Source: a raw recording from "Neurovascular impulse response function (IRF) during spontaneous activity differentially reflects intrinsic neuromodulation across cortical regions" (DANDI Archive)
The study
The authors use widefield imaging of dorsal cortex in awake, head-fixed mice to compare spontaneous population neuronal activity, haemoglobin changes and release of norepinephrine or acetylcholine, while tracking pupil, whisking and body movement as signs of arousal.

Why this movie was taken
It is one of many resting-state recordings, not chosen for what it shows, so it may be uneventful. Female Thy1-jRGECO1a mouse Thy1_207, windows over both hemispheres, anterior up (picture may be rotated or mirrored), no stimulus. Left: neuronal calcium (jRGECO1a). Middle: acetylcholine (GRAB-ACh). Right: total haemoglobin (blood volume; dilating vessels brighten). All panels show the same field as change from each pixel's clip median, brighter is more; outside exposed cortex is black. Clip 0 to 54 s, 0.3 s per frame; the middle and right panels are sampled every 0.6 s with one frame interpolated between. Fluorescence was corrected for haemoglobin absorption, but vessel artefacts can remain; motion and bleaching were not corrected. Single cells are not resolved; spatial scale not recorded. Pupil is 23 to 32% of eye diameter (recording median 23), widest around 22 to 26 s; whisking is highest at 12 to 14 and 16 to 18 s, body movement at 8 to 10 s.

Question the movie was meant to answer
How do spontaneous neuronal calcium, acetylcholine and blood volume vary across the cortex and relate to each other and to arousal?

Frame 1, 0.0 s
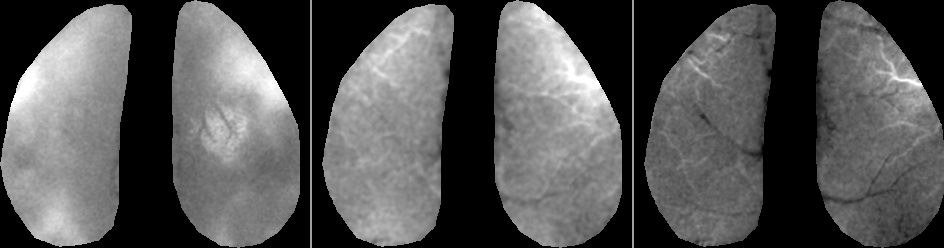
This is the dorsal cortex of an awake mouse, where excitatory pyramidal neurons, cholinergic axons and the pial and parenchymal vessels share the same tissue. jRGECO1a reports pooled calcium from Thy1-expressing neurons, and GRAB-ACh reports acetylcholine, released mostly by basal forebrain axons. In other work, local firing relaxes arteriolar smooth muscle so that blood volume rises about a second later, while arousal-linked neuromodulators shift both neuronal excitability and vessel tone. With no stimulus, the recording asks how far these signals follow each other and the animal's spontaneous arousal.

The cortex starts in an active state: calcium is above its clip median almost everywhere, most in anterolateral cortex of both hemispheres (about 8%), probably sensorimotor areas linked across the callosum, with posterior cortex stronger on one side. One hemisphere also holds a compact central patch with no visible mirror partner. Its fine texture and crisp vessel outlines suggest a superficial source, perhaps dendrites and neuropil. A local tissue abnormality is possible but unlikely, because another recording of this mouse shows the same texture on both sides.

Branching surface vessels, probably arteries, hold extra blood anterolaterally and look dilated, while other large vessels sit below their median. Acetylcholine signal is raised across the cortex, most strongly anterolaterally on the patch side, but its bright branches there match those vessels, so part of that signal is probably residual haemoglobin artefact.

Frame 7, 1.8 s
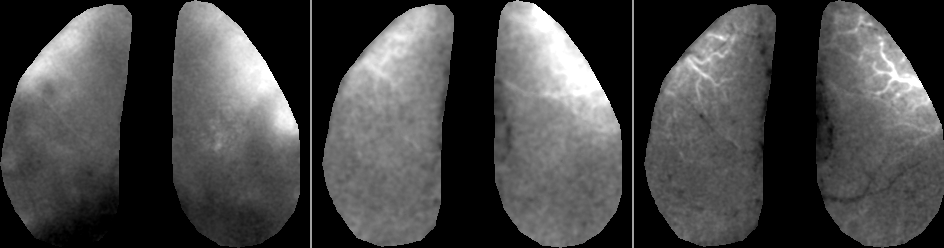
Pyramidal neurons in anterolateral cortex fire together in a brief bilateral surge, and local blood volume rises just behind it. Calcium peaks at about 0.6 to 0.9 s, most strongly in the patch-bearing hemisphere, then recedes to a lateral focus there, while posterior cortex falls below its median, deepest posteromedially in the other hemisphere. That probably reflects withdrawn excitatory drive in a quieter network state, though local inhibition is possible.

The anterolateral arterial trees fill from about 1.2 s and are still brightening, a lag that fits activity-driven relaxation of arteriolar smooth muscle, although arousal could drive both.

Acetylcholine signal does not surge with calcium. It stays near its starting level anterolaterally and falls by about 1 to 2% in central and posterior cortex, probably as release wanes with the quieter state. A small anterolateral gain at 1.8 s coincides with the strongest arterial filling, so vessel artefact is at least as likely there as release.

The patch loses most of its signal within about 0.9 s of its 0.6 s peak, so its brightness was transient activity rather than fixed structure.

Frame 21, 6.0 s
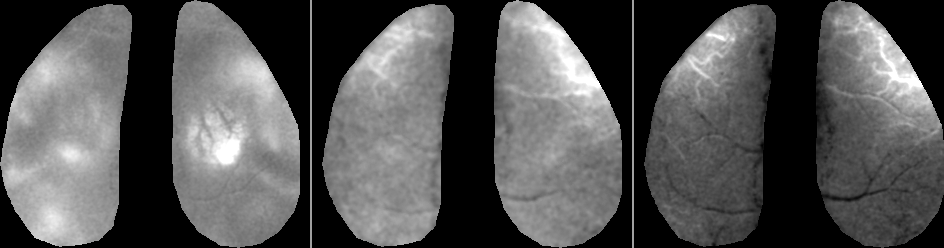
Pyramidal neurons switch from repeated anterolateral surges to a broader, multifocal burst. Anterolateral calcium fades by 3.3 s, then rebounds in both hemispheres from 3.9 to 5.1 s, regaining nearly 8% on the patch side, and drops sharply by 5.4 s. Within the next 0.6 s the central patch reignites, crossed by dark vessels that probably shadow fluorescent tissue beneath. A weaker focus appears near the mirror position, which qualifies the earlier "no visible mirror partner" and suggests callosal or shared thalamic drive, with the patch side more excitable. The posterior trough shifts laterally by 2.4 s and is largely gone by 3.3 s, returning briefly during the rebound.

Anterolateral arteries stay filled throughout, consistent with the repeated surges, slow recovery of smooth-muscle tone or continued arousal drive. Blood volume has not risen over the patch, as expected if vessels lag.

Acetylcholine signal rises diffusely from 4.8 to 6.0 s, by 2 to 3% even in central and posterior cortex, while blood volume there is flat. This favours real release beginning just before or with the burst. Anterolaterally the pattern is branched, so artefact still limits that region.

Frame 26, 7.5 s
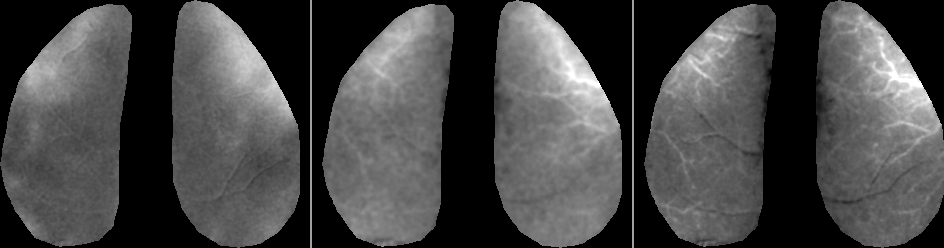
Pyramidal neurons end the multifocal burst almost at once and activity returns to anterolateral cortex. By 6.3 s the patch and its mirror focus have mostly faded, so the burst was brief and synchronous. A bilateral surge of anterolateral and lateral cortex follows at 6.6 s, stays strong laterally at 6.9 s, then persists longer in the patch-bearing hemisphere before weakening by 7.5 s. The patch flickers faintly alongside it, suggesting that it stays excitable, while posterior calcium sinks, probably as shared excitatory drive is withdrawn.

Blood volume rises across nearly the whole cortex by 6.6 s, by about 1 to 1.7 µM in central and posterior tissue, then partly falls back by 7.2 s. Fine lateral and posterior branches, probably arterioles, stand out as it does. A lag of about 0.6 s behind the broad burst fits a vascular response, though so brief and widespread a rise could also reflect arousal or pressure changes before the 8 s movement. It includes the patch without being focal there, and a large posterior vessel, probably a vein, stays low.

Acetylcholine signal eases in central and posterior cortex while blood rises, so it is not simply following haemoglobin there. Its lateral branches match the filling vessels and remain artefact-prone.

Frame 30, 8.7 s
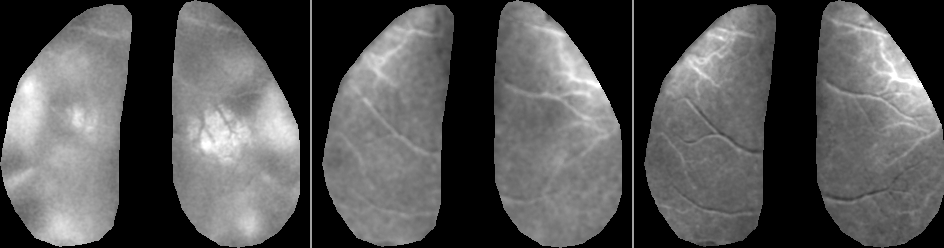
Pyramidal neurons fire in a large, multifocal bilateral burst as the animal starts its 8 to 10 s movement. The anterolateral surge collapses by 7.8 s, and central cortex builds modestly at 8.1 to 8.4 s while lateral cortex stays low. Within the next 0.3 s, lateral and posterior areas, the patch and its now clear mirror focus light up together. This near-simultaneity favours a shared drive, probably movement-related sensory input or motor feedback, possibly with arousal; the central foci may be limb somatosensory areas. The mirrored recruitment weakens the idea of abnormal tissue, though the patch remains stronger.

Blood volume has not risen over the new foci, too early for a vascular response, while the anterolateral filling eases after about 7.8 s. Large vessels gain paired dark and bright edges from 8.1 to 8.7 s, so brain movement probably contributes rather than constriction.

Acetylcholine shows no matching burst; its sharper branches lie on those same vessels, so they are not evidence of release.

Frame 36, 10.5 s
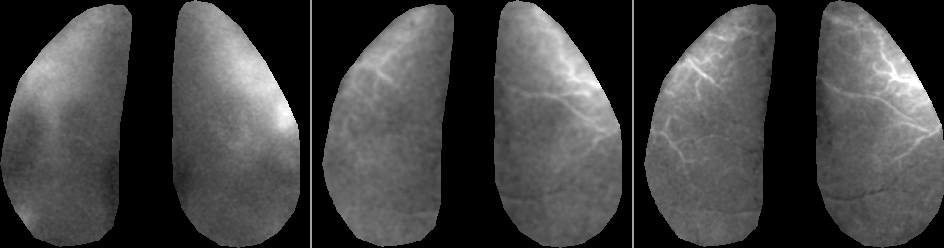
Pyramidal neurons leave the movement-related burst one region at a time and swing back to the anterolateral state. The mirror focus loses its compact form by 9.0 s, while lateral cortex stays active to about 9.3 s and the patch flickers until 9.9 s. Posterior cortex in the patch-bearing hemisphere drops first, at 9.6 s, and the other side follows, so withdrawal of drive is not perfectly bilateral. Both anterolateral areas stay active throughout and strengthen at 10.2 s, longest on the patch side, as the rest falls to or just below its median. This repeated alternation suggests competing network states, though mutual suppression is a guess.

Blood volume falls across most tissue by 9.6 s, least where calcium had been high, while lateral arteriolar branches fill from about 9.3 s; that local difference fits a lagged response to the burst. Anterolateral trees refill from 9.9 s, barely before their surge, so arousal or earlier activity may contribute. The patch shows no focal rise. The paired vessel edges fade as movement ends, supporting brain motion.

Acetylcholine signal rises diffusely by about 1% at 9.0 s, and more anteriorly, during movement and with little blood gain, so movement-linked release is plausible. It then falls centrally and posteriorly by 10.5 s; its anterolateral branches still match arteries.

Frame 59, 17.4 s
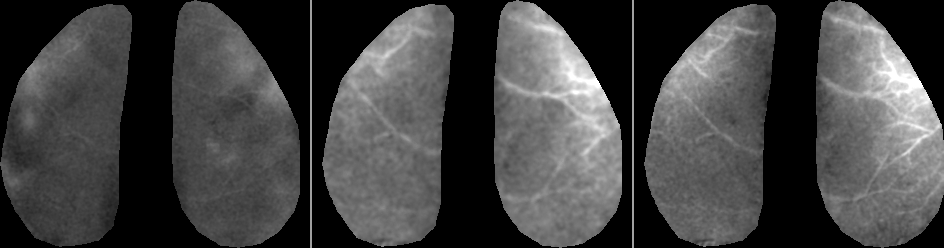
Pyramidal neurons in the patch-bearing hemisphere fire in a large burst during the second whisking bout, then fall nearly quiet. After the 10.5 s surge breaks into scattered central and lateral foci, anterolateral cortex surges again from 13.2 to 14.1 s, late in the first bout. At 16.2 to 16.5 s calcium is high across much of the patch-bearing hemisphere, with a granular, vessel-crossed patch; the other hemisphere responds weakly. That asymmetry suggests local excitability or unilateral input on top of shared arousal drive. By 17.4 s only small foci remain.

Blood volume rises laterally and posteriorly on the burst side by 17.4 s, by about 0.7 µM on average against 0.1 µM opposite. The side and roughly one-second lag fit neurovascular coupling, although no focal rise marks the patch. Large branches that converge toward the midline brighten with it and are probably veins carrying the extra blood away. The other hemisphere's diagonal vessel, probably also a vein, brightened earlier, so that burst cannot explain it; arousal might.

Acetylcholine signal is diffusely higher in both hemispheres at 16.2 s, most posteriorly on the burst side, while blood volume there has not risen. This favours whisking-linked release, but vessel-shaped branches remain artefact-prone.

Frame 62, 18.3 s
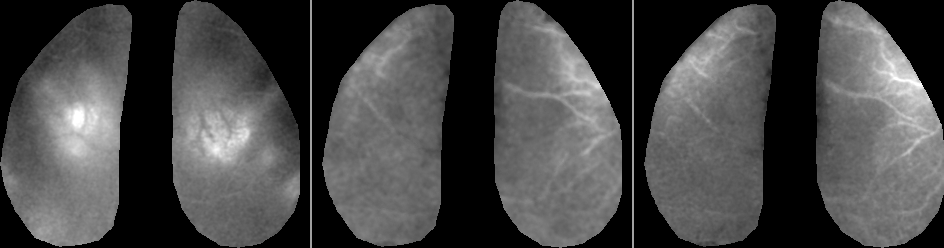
Pyramidal neurons go from near silence to a strong, bilateral burst in central cortex as the whisking bout ends. The leftover lateral foci fade by 17.7 s and anterolateral calcium sinks further by 18.0 s. Within the next 0.3 s the patch and its mirror focus ignite together, with broader medial and posterior activity around them, while anterolateral cortex stays low. This synchrony favours shared thalamic or callosal drive, perhaps with rebound from the quiet period. A limb or postural movement is possible, if the foci are limb areas. The mirror focus now has the brightest core, so the earlier idea that the patch side is consistently more excitable needs correcting: the dominant side varies.

Blood volume eases in central and anterior tissue during the lull, and the posterior branches and the other hemisphere's diagonal vessel, probably veins, lose contrast; anterolateral arterial trees stay filled. It is too early to judge a vascular response to the burst.

Acetylcholine signal falls diffusely, which fits waning release after whisking, but fading vessel artefact contributes. No matching burst appears, although this last sample is interpolated.

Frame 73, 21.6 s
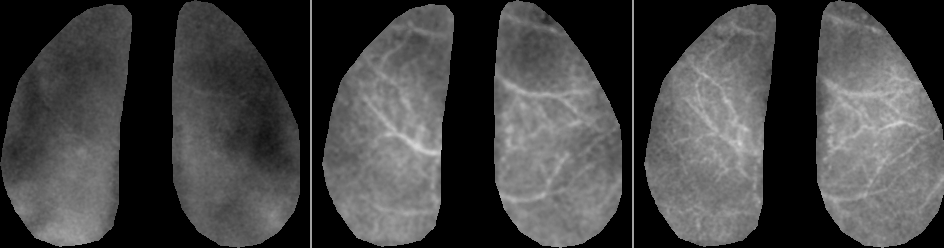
Pyramidal neurons repeat the central burst more strongly, pass activity to posterior cortex, then fall quiet together. The first burst has largely gone by 18.9 s. The patch rekindles at 19.2 s, stays active and peaks at 20.7 s, when the mirror focus is just as strong, while anterolateral cortex stays low. Posterior cortex in both hemispheres joins at 20.7 s and dominates at 21.0 s, but by 21.6 s only weak posterior activity remains and lateral cortex on the patch side is low. Shared thalamocortical or callosal drive could explain this recruitment, and its withdrawal the abrupt end.

Blood volume follows twice. It rises over central cortex of both hemispheres by 19.2 s, about 0.9 s after the first burst, and again by 21.0 to 21.6 s after the stronger one, gaining about 2 µM over both foci. Each rise has nearly the same map as its burst and is stronger over the foci than around them, with fine arterial branches filling, while anterolateral trees drain. This is clear neurovascular coupling, patch included.

Acetylcholine signal rises centrally at 19.2 s, as blood does, then jumps 1 to 2% by 21.0 s, most posteriorly, as posterior neurons fire. Release is plausible, but blood rises with it and the sharp branches match vessels.

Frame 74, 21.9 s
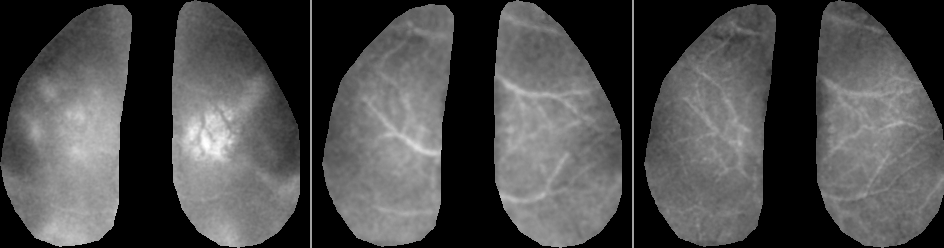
Pyramidal neurons in central cortex fire again within 0.3 s of the quiet at 21.6 s, so that "abrupt end" was only a pause between bursts. The patch ignites very strongly, with fine granularity cut by dark vessels. The other hemisphere rises at the same time and almost as much on average (about 5% against 6%), but more diffusely, with smaller foci. A faint band reaches anterolaterally from the patch, while lateral cortex beside it recovers only partly and anterior cortex stays low. This points to shared thalamic or callosal drive, concentrated more sharply on the patch side this time. With bursts at 18.3, 19.2 and 20.7 s, it suggests excitability waxing and waning every 0.9 to 1.5 s. The pupil is nearing its widest, so arousal may contribute, though no strong whisking or body movement accompanies it.

Arterial filling softens slightly instead of rising, as expected this early; it reflects earlier bursts. Acetylcholine shows no matching focus, but both signals are interpolated here, so a fast change could be missed.

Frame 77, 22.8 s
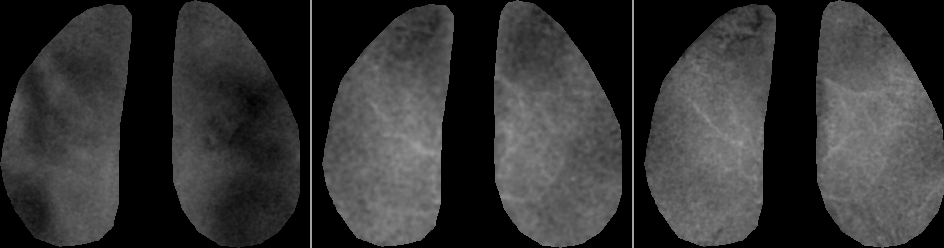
Pyramidal neurons hold the central burst until about 22.2 s, then fall into a bilateral quiet state. At 22.2 s the mirror focus becomes compact as the patch stays strong. By 22.5 s the patch has gone while the mirror focus lingers, so the hemispheres share the burst but not its ending. By 22.8 s calcium is low almost everywhere, deepest laterally and posteriorly on the patch side, and the patch is slightly below its surroundings. Such a rapid fall suggests synchronous loss of excitatory drive, perhaps with burst-recruited inhibition or adaptation.

Blood volume over central cortex drops by about half by 22.2 s and fine arterial branches lose contrast. What remains is a diffuse central excess, possibly in parenchymal vessels and reflecting several bursts; it shows no second peak after the 21.9 s burst.

Acetylcholine signal is high at 22.2 s, when blood has already dropped, then falls by 2 to 3% across the cortex by 22.8 s, most anteriorly, while blood volume is flat. A real pulse of release that ends with the burst is therefore plausible. With the pupil near its widest, acetylcholine does not simply track pupil size; its fading branches remain artefact-prone.

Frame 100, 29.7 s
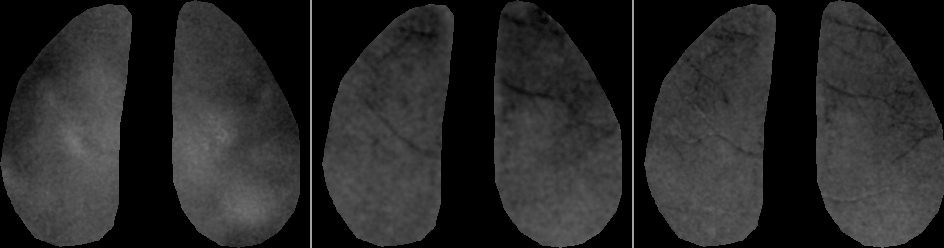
Pyramidal neurons keep cycling through mirrored networks rather than staying quiet, with one clear lapse in symmetry. Medial and central cortex recovers weakly at 24.0 s. At 24.3 s posterior cortex fires strongly in both hemispheres (5 to 7%), and by 24.6 s the patch and its mirror region are below their medians. Medial, lateral and posterior areas are modestly active near 26.1 to 26.4 s. At 27.9 s posterior cortex opposite the patch bursts with little response on the patch side, posterolateral foci stand out at 28.5 s, and by 29.7 s weak central activity returns. The usual pairing fits shared thalamic or callosal drive moving between sensory networks, while the one-sided burst shows that each hemisphere can be driven alone; the areas' identities are a guess.

Blood volume is low by 24.0 s after the quiet spell, then rises widely by 25.2 s, about 0.9 s after the posterior burst and most strongly in posterior cortex opposite the patch. That fits neurovascular coupling on top of a broader change. By 29.7 s large anterior vessels hold less blood again.

Acetylcholine signal is diffusely high at 26.4 s, even anteriorly, while blood volume is flat, which favours real release late in the wide-pupil period. It then declines, deepest anteriorly; its dark branches at 29.7 s match large vessels and are probably artefact.

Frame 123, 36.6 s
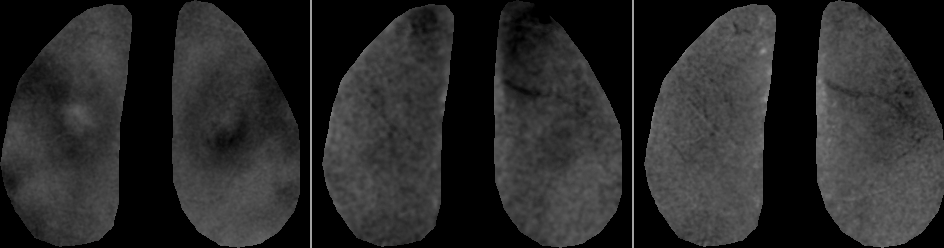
Pyramidal neurons in central cortex sit in a suppressed state broken by two brief bursts. The patch is already about 3% below its median at 31.5 to 31.8 s. At 32.1 s it ignites moderately with central cortex of both hemispheres, and by 33.0 s central calcium has collapsed while lateral areas stay active. A second, weaker bilateral central rise comes at 33.3 s, and the trough returns by 34.2 s. As posterior and anterolateral areas recover at 35.4 s, the patch and its mirror region remain low. Because the trough preceded the burst as well as following it, reduced thalamic or other excitatory drive explains it better than adaptation or burst-recruited inhibition alone. By 36.6 s a small mirror focus rekindles alone, so recovery is not bilateral.

Blood volume shows no central filling after either burst. Posterior branches brighten only briefly at 35.4 s, while a large anterior vessel running to the midline on the patch side, probably a vein, loses blood, so coupling looks weak here.

Acetylcholine signal recovers from its 30.0 s low as blood does by 31.2 s, so that rise is ambiguous. It falls by 33.0 s, most anteriorly, without comparable blood loss, which makes reduced release plausible; the dark branches match the large vessels.

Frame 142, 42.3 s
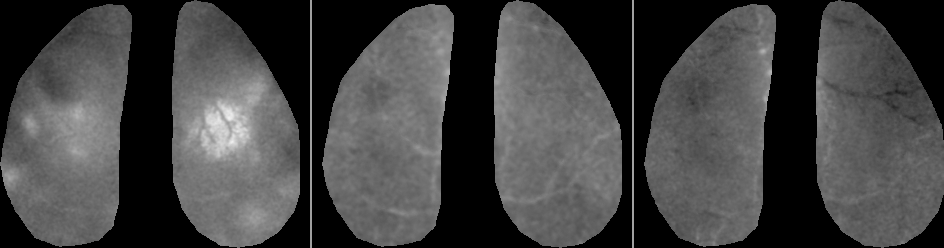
Pyramidal neurons stay mostly suppressed in central cortex while activity circulates around it, pass through a cortex-wide quiet, then fire in a very strong burst. The mirror focus's rekindling fails; lateral areas light up at 37.5 s and anterolateral margins at 38.4 s. At 39.3 to 40.2 s almost all areas are 2 to 4% below median, apart from posterolateral foci. At 40.8 s medial and central cortex rises in both hemispheres, fades, and rises weakly again at 41.7 s. At 42.3 s the patch ignites, with weaker foci across the other hemisphere. The long central low was therefore interrupted, and the failed attempts before the burst suggest thalamic drive returning in steps rather than simple recovery from adaptation.

Blood volume falls in both hemispheres by 38.4 s, recovers by 39.6 s, dips at 40.8 s and rises again to 42.0 s, while large anterior vessels, probably veins, stay low at 41.4 s. The widespread swings suggest changing vessel tone or arousal. A vascular response to this burst is not yet due.

Acetylcholine signal bottoms out at 38.4 s, then climbs diffusely to about 1% above median by 42.0 s. Blood volume rises over the last second too, so release before the burst is plausible but not cleanly separated; the last sample is interpolated and the bright branches match vessels.

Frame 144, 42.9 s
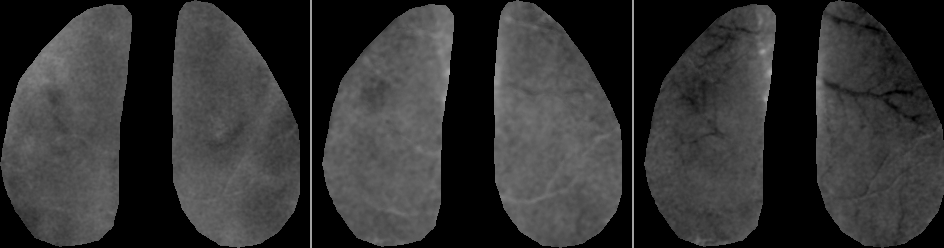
Pyramidal neurons shut most of the burst down within about 0.3 s, and activity spills briefly into neighbouring areas before both hemispheres settle near their medians. By 42.6 s only a small medial remnant of the patch is still active, and the other hemisphere's foci have mostly faded. A narrow posterolateral band lights up on the patch side beside posterior cortex that has swung from active to low. A weaker anterolateral band appears in the other hemisphere. Both bands are nearly gone by 42.9 s, when a crescent on the patch's posterolateral rim, firing strongly 0.6 s earlier, sits below its surroundings. That local trough suggests adaptation or burst-recruited inhibition on top of any wider loss of thalamic drive.

Blood volume drops across the tissue of both hemispheres as well as in large anterior vessels, probably veins, and in central branches opposite the patch. So broad a loss runs against a local dilation and fits rising vascular tone, falling arousal or a brief pressure change better than a response to this burst.

Acetylcholine signal stays high at 42.6 s, then dips diffusely, possibly as release wanes, though blood falls with it. Both signals are interpolated at 42.9 s, and the darkest acetylcholine features match those vessels.

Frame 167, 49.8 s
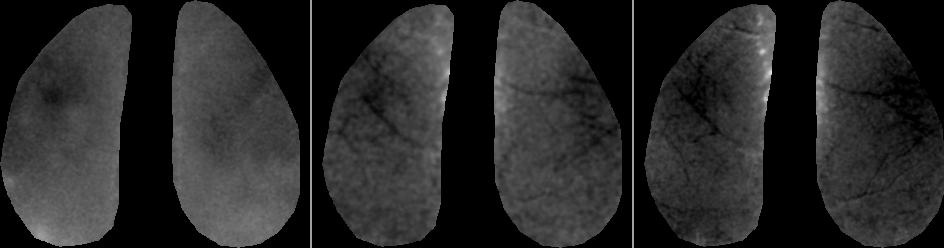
Pyramidal neurons fire a train of four bilateral central bursts about 1.2 to 1.5 s apart, then fall quiet. The first, at 43.5 s, is broad and includes medial and posterior cortex, only 1.2 s after the previous burst. Posterolateral cortex on the patch side is active at 43.8 to 44.1 s while posterior cortex sinks. Central bursts follow at 45.0 and 46.2 s, strongest in the patch and shared by its mirror focus, and again at 47.7 s after a lull in which lateral cortex on the patch side is deeply low. From 48.3 to 49.2 s the central areas are low as margins opposite the patch activate; by 49.8 s posterior cortex is modestly the most active. This regular repetition favours rhythmic shared drive over fixed adaptation.

Blood volume shows no clear focal filling after these bursts. It is low across both hemispheres at 43.2 to 43.8 s, recovers partly by 44.4 s, falls again to 48.0 s and swings up and down once more, so broad changes in tone, pressure or arousal outweigh any local dilation.

Acetylcholine signal is modestly raised at 46.2 s without a blood rise, then falls. It stays low at 48.6 s despite blood recovery, so reduced release is plausible, although its dark branches match large vessels. A low anterolateral spot opposite the patch appears in all three signals, so it may be partly artefact.

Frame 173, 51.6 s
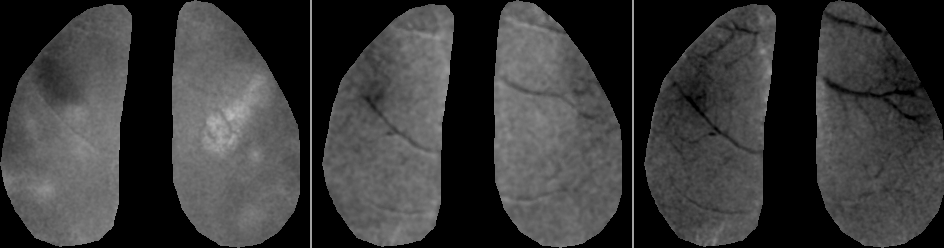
Pyramidal neurons fire another strong central burst, then pass activity to the margins before central cortex partly recovers. At 50.1 s the patch ignites, with a broader, weaker mirror focus; by 50.4 s both have collapsed. Posterior cortex sinks bilaterally, deepest at 50.7 s, and by 51.3 s the patch side's lateral edge and anteromedial cortex of both hemispheres are active around a central trough. At 51.6 s the patch rekindles with an anterolateral arm. Recovery within 1.5 s again favours changing thalamic or callosal drive over fixed adaptation. The low spot opposite the patch varies in depth with calcium, so it is probably not all artefact.

Blood volume rises by about 2 µM across both hemispheres between 50.4 and 51.0 s, slightly more over the patch than around it, and is falling again by 51.6 s; large vessels running to the midline, probably veins, stay darker than the tissue. The lag fits coupling to the burst, but most of the change is cortex-wide. It is too fast for vasomotion, which runs at about 0.05 to 0.25 Hz in awake mice [PMC12361817], so a pulse, breathing or pressure change is a likelier addition.

Acetylcholine signal dips at 50.4 s, then climbs to 51.6 s while blood volume falls. Renewed release is plausible; the dark branches remain vessel artefact.

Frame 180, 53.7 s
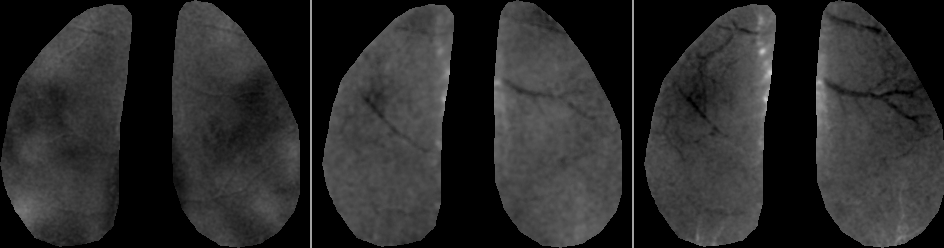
Pyramidal neurons fire one more central burst, then fall into bilateral quiet. By 51.9 s patch activity shrinks to its anterolateral part while the mirror focus turns compact. At 52.2 s the anterolateral margins of both hemispheres take over. The patch reignites at 52.8 s amid broad medial activity and falls below its surroundings by 53.1 s as the mirror focus lingers. By 53.7 s calcium is low, deepest centrally and laterally on the patch side, with modest posterolateral activity in both hemispheres. Bursts about 1.2 s apart again suggest rhythmic shared drive, with each hemisphere switching off separately.

Large vessels running to the midline, probably veins, stay dark. Posterior branches deepen at 52.8 s, then recover by 53.7 s as tissue blood volume rises slightly and diffusely; this could be a lagged response to the burst, but it is no larger than the ordinary sample-to-sample variation.

Acetylcholine signal dips at 52.2 s, then partly recovers, so release may fluctuate, though vessel-shaped features remain suspect. Its bright medial edge matches the blood panel, so it is probably vascular or motion-related.

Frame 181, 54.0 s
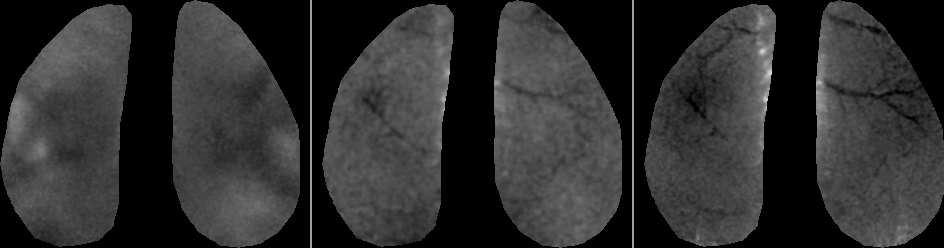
Pyramidal neurons break the bilateral quiet within 0.3 s by firing at the lateral margins, so the quiet at 53.7 s was only another pause. Opposite the patch, a lateral strip and a separate compact posterolateral focus light up. The patch side answers with a weaker lateral focus, and anterior cortex rises modestly in both hemispheres. Central cortex, including the patch, stays low. This resembles earlier cycles in which activity moved to the margins after a central burst, and the rough mirroring suggests shared thalamic or callosal drive, perhaps to lateral sensory areas. Elsewhere posterolateral activity fades, while broader posterior cortex gains on the patch side only, so the hemispheres are not locked together.

Large vessels running to the midline, probably veins, stay dark, and no lateral filling is due yet. Acetylcholine shows no matching lateral rise. Its slight posterior drop opposite the patch could be waning release, but it is small, and the dark branches still match vessels.

